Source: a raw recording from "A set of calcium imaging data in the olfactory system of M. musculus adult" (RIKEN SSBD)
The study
The collection holds in vivo two-photon GCaMP recordings from the adult mouse olfactory system (sensory neurons, their axon terminals in glomeruli, mitral/tufted cells), made to compare activity during nasal airflow and during odors at several dilutions.

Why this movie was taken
It is one recording of a concentration series that includes acetophenone and guaiacol trials; the file name marks it as a blank (no odor, inferred). The mouse is living and tracheotomized, with artificial sniffing at one cycle per 0.6 s (inferred). GCaMP3 (brighter when calcium rises) is in mitral/tufted cells, probably dendrites in glomeruli (inferred). Both panels show the same 505 x 24 µm strip. Top: gray fluorescence, fixed contrast, lightly smoothed. Bottom: dF/F against the mean of 48-53 s, 4 µm blur: black no change, red +30%, yellow +80%, white +150% or more, blue -25%, cyan -50%. 198 frames, 0.111 s apart, each the mean of 3 scans, cover 48.0-69.8 s of a 73 s recording. Stimulus times are not recorded; odor onset in the odor trials is inferred at about 55 s. No sniff trace, and no motion or bleaching correction, so shifts or drift can alter dF/F.

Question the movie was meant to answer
Without odor, does the signal in this strip change over time or with the sniff cycle, and if so where and when?

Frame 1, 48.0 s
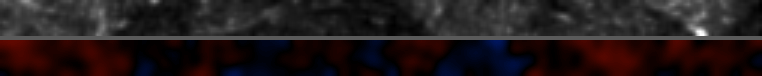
Mitral and tufted cells, the output neurons of the olfactory bulb, are being filmed through GCaMP3 in what are probably their dendritic tufts inside glomeruli. Each glomerulus normally gathers axons from sensory neurons that express the same receptor. Their glutamate depolarizes the tufts, calcium enters through NMDA receptors and voltage-gated channels, and local interneurons limit the response. In other work, many sensory neurons also respond to the pressure of airflow, so sniffing clean air can drive glomeruli in rhythm.

This trial probably tests that drive alone, with air drawn through the nose every 0.6 s and no odor. About five frames cover each cycle. GCaMP3 took about 0.2 s to decay in beating heart cells (PMC4630588), so successive sniffs may overlap in the signal but need not merge.

At the start, the dendrites appear to be near their resting calcium level. Broad patches of neuropil sit modestly above the 48-53 s mean while others sit slightly below it, and none shows a strong response. These differences could reflect ongoing activity, sniff phase, noise or small tissue movement, and one frame cannot separate them. The brightest compact structure, perhaps a cell body or thick dendrite, is hardly above its own mean, so its brightness probably reflects more indicator or higher resting calcium rather than a response now.

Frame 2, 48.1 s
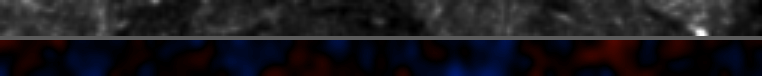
The dendrites show no calcium response to a stimulus over this tenth of a second, but their signal has begun to fall. At the end of the strip farthest from the bright compact structure, the neuropil drops from about 5% above its mean to the mean itself, and the regions near the bright structure lose about 3%. Averaged over patches this large, a change of that size is too big for photon noise. Calcium clearing after a sniff could produce it, since GCaMP3 fell within about 0.2 s in beating heart cells (PMC4630588). A small focus change remains possible.

Neuropil beside the bright structure is still weakly raised, though less extensively, and a patch nearer the middle stays slightly low. Two frames cover less than a fifth of a sniff cycle, too little to show a rhythm. The bright structure slips only about 3%, much like the neuropil beside it, consistent with a mostly steady resting signal.

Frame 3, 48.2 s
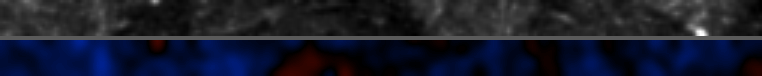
The mitral and tufted dendrites are reaching a shared low point. Most of the strip now reads 3-7% below its mean, including the far end, the patch next to it and the neuropil around the bright compact structure, while the dim middle is unchanged. The far end has fallen by about 12% in two even steps since the start, so this is a progressive decline over 0.2 s rather than a sudden jump. Calcium clearing together between sniffs could explain it, because every glomerulus shares the same airflow. The tissue does not slide sideways, but a small focus change with breathing or pulse is not excluded. If the cause is sniff phase, the dip should return every 0.6 s.

No part of the strip shows a strong response. The raised neuropil near the bright structure is gone, so its signal was brief, whereas the patch nearer the middle is still about 3% low and has simply been joined by its neighbours.

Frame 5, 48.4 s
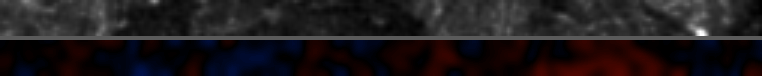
The mitral and tufted dendrites are starting a weak calcium rise. Neuropil across most of the strip stays 3-7% below its mean for about two frames, then returns to or just above it within roughly 0.1 s. The gain is clearest in neuropil beside the bright compact structure, on the side toward the middle, where it climbs from about 3% below to 5% above. The patch toward the far end climbs too but is still slightly low. GCaMP3 can brighten this quickly when calcium enters, so glutamate released by airflow-driven sensory neurons could produce the rise.

Neuropil near the bright structure was also raised at the start, so its return after about 0.4 s is compatible with a 0.6 s sniff rhythm. The animal's own breathing, which the tracheotomy separates from nasal airflow, could instead move tissue on a similar timescale.

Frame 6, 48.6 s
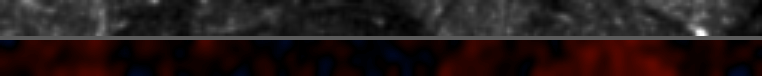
The mitral and tufted dendrites are continuing their weak rise, now in more than one region. Neuropil beside the bright compact structure stays raised for a second frame and strengthens slightly to about 7% above its mean, the raised area extends toward the middle, and the far end climbs from near its mean to about 4% above it. The stretch between stays close to its mean, and the low patch there has recovered. Fine neuropil structures hold their positions, so a sideways shift is unlikely; a change in focus is not excluded.

Both ends were also raised at the start, nearly one 0.6 s sniff ago, with a shared trough between. Airflow-driven sensory input, stronger in some glomeruli than others, could produce this uneven return. The rise is small, and one repeat cannot establish a rhythm or separate it from breathing-related movement.

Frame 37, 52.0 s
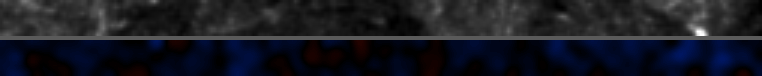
The mitral and tufted dendrites are still near their resting calcium level, with no strong response and no build-up, but several more sniffs now show a regular fluctuation every 0.6 s. In the latest cycle, neuropil at the far end and near the bright compact structure is raised at about 51.5-51.7 s, falls to a trough at 51.9 s and is still slightly low now, while the dim middle hardly changes.

The high phase falls about 3.0 s after the rise at 48.6 s, and the low phase about 3.6 s after the early dip, five and six sniff cycles, so a sniff-phase origin gains support. Airflow-driven glutamate release could pace it; in anesthetized and awake mice, sensory axon terminals and bulb output neurons lock to the sniff without odor (PMC7378796).

The far end swings most, from about 9% above to 7% below its mean over 0.3 s, a fall that GCaMP3 can follow. The earlier rise was strongest near the bright structure, so single cycles vary between glomeruli. Fine structures stay in place, arguing against sideways movement but not a rhythmic focus change.

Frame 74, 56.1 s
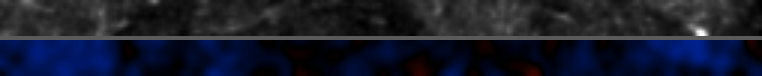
The mitral and tufted dendrites keep their weak sniff-rate rhythm, interrupted by one unusually strong sniff at about 54.0 s. On that cycle nearly the whole strip brightens together, the patch next to the far end most, to about 20% above its mean, and the neuropil beyond the middle and around the bright compact structure to about 10%. The patch is back near its usual range within two sniffs. A stronger breath of air, a trace of odor or a brief excitable state could each recruit more glutamate release; nothing here separates them.

There is no sustained rise after 55 s, when odor would begin in an odor trial. In the last cycle much of the neuropil climbs from a few percent below its mean at 55.5 s to about 4-7% above it at 55.7-55.9 s, then falls back by 56.1 s. This peak is about 4.2 s, or seven sniffs, after the one near 51.6 s.

The pattern is uneven: the far end and its neighbouring patch swing clearly, while the dim stretch rises little, and limits that follow visible tissue borders fit glomeruli with different input. Around the bright structure the cycle average has drifted about 4% below its mean, a possible early loss of drive. A rhythmic focus change could still contribute.

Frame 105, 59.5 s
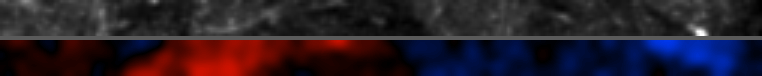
The mitral and tufted dendrites have split into two lasting states: calcium has risen in one group of probable glomeruli and fallen in another. The patch next to the far end steps up over about two sniffs from 56.4 s, peaks near 30% on average at 57.5-57.6 s and stays raised, still reaching about 25% at 59.4 s. The dim stretch beside it rises by a few percent. Neuropil beyond a visible tissue border sinks about 5% below its mean from about 56.5 s. Around the bright compact structure the fall is slower and deeper, building over several sniffs to about 12-16% below. The far end mainly keeps swinging with the sniff.

Stronger sensory input could excite the raised tufts while periglomerular and short-axon cells, which inhibit projection neurons, suppress others; weaker airflow-driven input could also cause the fall. The sniff swing grows in the raised patch and shrinks to about half around the bright structure, as expected if drive itself has changed; one shared movement would not do this. Bleaching cannot explain the gain. Fine structures hold, and the raised patch lies between less-changed neighbours, so a simple focus tilt fits poorly.

The lack of sustained change at 56.1 s did not last. This pattern resembles an odor response, so the inferred "blank" label is uncertain; residual odor, altered airflow or spontaneous state change are alternatives.

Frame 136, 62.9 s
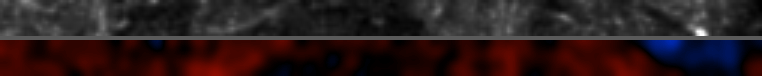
The mitral and tufted dendrites hold the two-state pattern through about 62.4 s and then leave it within roughly one sniff. Until then the patch next to the far end keeps a raised average with sniff pulses on top, about 22-25% at first and 17% at 62.4 s, while neuropil around the bright compact structure stays about 13% below its mean. The patch then falls to its mean by 62.7 s and is rising again now to about 9%. Neuropil beyond the tissue border recovers and is about 6-7% above its mean at this peak. The trough at 62.7 s falls about 10.8 s, or 18 sniffs, after the one at 51.9 s.

The tissue around the bright structure lags: it begins to recover only at about 62.8 s and is still 4-5% low beside raised neighbours. This sharp boundary argues against a smooth focus tilt and suggests local suppression or weaker input to one probable glomerulus, now lifting. Bleaching would not reverse.

A transient extra drive that has just ended, with its inhibition lifting unevenly, could explain this. It would fit a brief odor ending, but also altered airflow or a passing spontaneous state, so the blank label remains unsettled.

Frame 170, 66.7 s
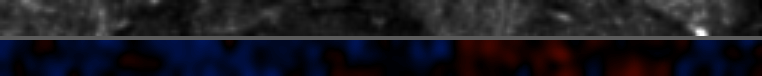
The mitral and tufted dendrites have left the two-state pattern and partly reversed it. Neuropil beyond the tissue border, which had been lowered, overshoots first: at 63.5-64.2 s its sniff peaks reach about 10%, then settle to about 5-8%. The patch next to the far end sinks the other way, and from about 64 s its cycle average is roughly 5% below its mean, with peaks only approaching it; the dim stretch beside it also stays slightly low. Around the bright compact structure the last few percent of suppression fade over about two seconds, so it outlasted the recovery elsewhere but was not permanent.

The overshoot fits a rebound of tufts released from inhibition, while the previously excited tufts may be undershooting because their sensory neurons have adapted or inhibition lingers. This would fit the aftermath of a brief stimulus, but does not identify one. Bleaching could deepen the low side but not produce the overshoot.

The sniff-rate rhythm persists: the trough at 66.3 s falls 3.6 s, six sniffs, after the one at 62.7 s. Airflow probably still paces the tissue, mainly through sensory input, though a movement contribution is not excluded.

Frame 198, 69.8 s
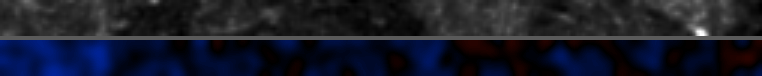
The mitral and tufted dendrites have largely returned to their sniff-rate swing, with little left of the two-state pattern. Over the last cycle they go from a trough at 69.2-69.4 s, five sniffs after the one at 66.3 s, to a peak at 69.6 s and back down by 69.8 s. The patch next to the far end, lowest at about 68-68.5 s, now peaks about 3% above its mean, so its undershoot was fading, and neuropil around the bright compact structure joins the peak at about 6%.

The far end has drifted down instead: its cycle average sinks from about 4-5% below its mean near 66.5 s to 8% at 68-69 s, its trough now reaches about 13% below, and its peak only the mean, with a sharp limit at a tissue border. Uniform bleaching would not spare the neuropil elsewhere, so weaker drive or local inhibition of this probable glomerulus is possible, as is a local focus change. The regions reach this peak in the same frame, as expected if one airflow cycle paces them all; a movement shared by the tissue would also be synchronous.

Overall, the signal follows the sniff cycle, plus a transient regional shift whose cause, odor or not, is unresolved.

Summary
Mitral and tufted cells receive glutamate from sensory axons in glomeruli, and local interneurons limit their response. GCaMP3 reports the resulting calcium, probably in dendritic tufts. From 48 to 56 s these tufts stay near rest, with sniff-rate swings of about 15% from trough to peak at the far end, 10% in most other neuropil and under 2% in the dim middle, as expected if airflow drives some sensory neurons. Uncorrected detector offset probably makes all these sizes underestimates. One sniff at 54.0 s is unusually strong across nearly the whole strip, reaching about 20% in the patch next to the far end.

That patch then steps up from 56.4 s, peaks near 30% at 57.5-57.6 s and stays raised, still pulsing with the sniff, until about 62.5 s. Neuropil beyond a tissue border falls about 5% below its mean over the same period, and neuropil around the bright compact structure sinks more slowly to about 13%. Excitation of some glomeruli with inhibition of others could produce this.

After 62.5 s the pattern partly reverses: the lowered neuropil overshoots by about 10% at its peaks near 63.5-64.2 s, while the excited patch sits about 5% below its mean, lowest near 68-68.5 s, before recovering. The far end drifts down to about 8% below by 68-69 s. The sniff-rate swing continues throughout.

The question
Yes for the sniff cycle: the signal repeats every 0.60 s in the glomerular neuropil, largest at the far end and smallest in the dim middle. It is probably mostly neural. No sideways movement is measurable, and the swing grows in the excited patch while halving around the suppressed bright structure. In three acetophenone trials of the same mouse, the far-end swing drops from about 7% to 1-2% amplitude while that region is suppressed, yet persists elsewhere, which shared movement would not do. Without a sniff trace or reference dye, a small focus contribution cannot be excluded.

The signal also changes slowly, and the "blank" does not look like clean air alone. The two-state period lasts about 6 s, similar to the responses in the acetophenone trials, but starts about 1.3 s later and ends about 1 s later. Its pattern along the strip resembles the guaiacol 1:100 trial (correlation 0.82) and not acetophenone (-0.3 to -0.5).

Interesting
1. A guaiacol-like map in a supposed blank suggests trace odor in the delivery line or a mislabelled trial; a valve-related airflow change or a spontaneous switch seems less likely. I am confident of the timing and resemblance, not the cause, since only one guaiacol trial was compared. Repeated blanks with recorded valve, flow and photoionization signals, and weak guaiacol trials, would test it.

2. Suppression around the bright structure builds over several sniffs, is deeper than in neighbouring neuropil, and begins to lift only about half a sniff after theirs, with a sharp border. This suggests glomerulus-specific inhibition or reduced input. Confidence is moderate, because focus could vary. Imaging sensory terminals alongside tufts, with a static reference dye, then blocking GABA receptors locally, would separate these.

3. After the state ends, suppressed tufts overshoot and excited tufts undershoot, as rebound from inhibition and adaptation would produce. The later fall of the far end is local; that region also goes low after guaiacol but not after acetophenone, so it may be an odor aftermath rather than bleaching. Confidence is low. Varying stimulus duration, with a calcium-insensitive reference channel, would show whether these depend on the preceding response.

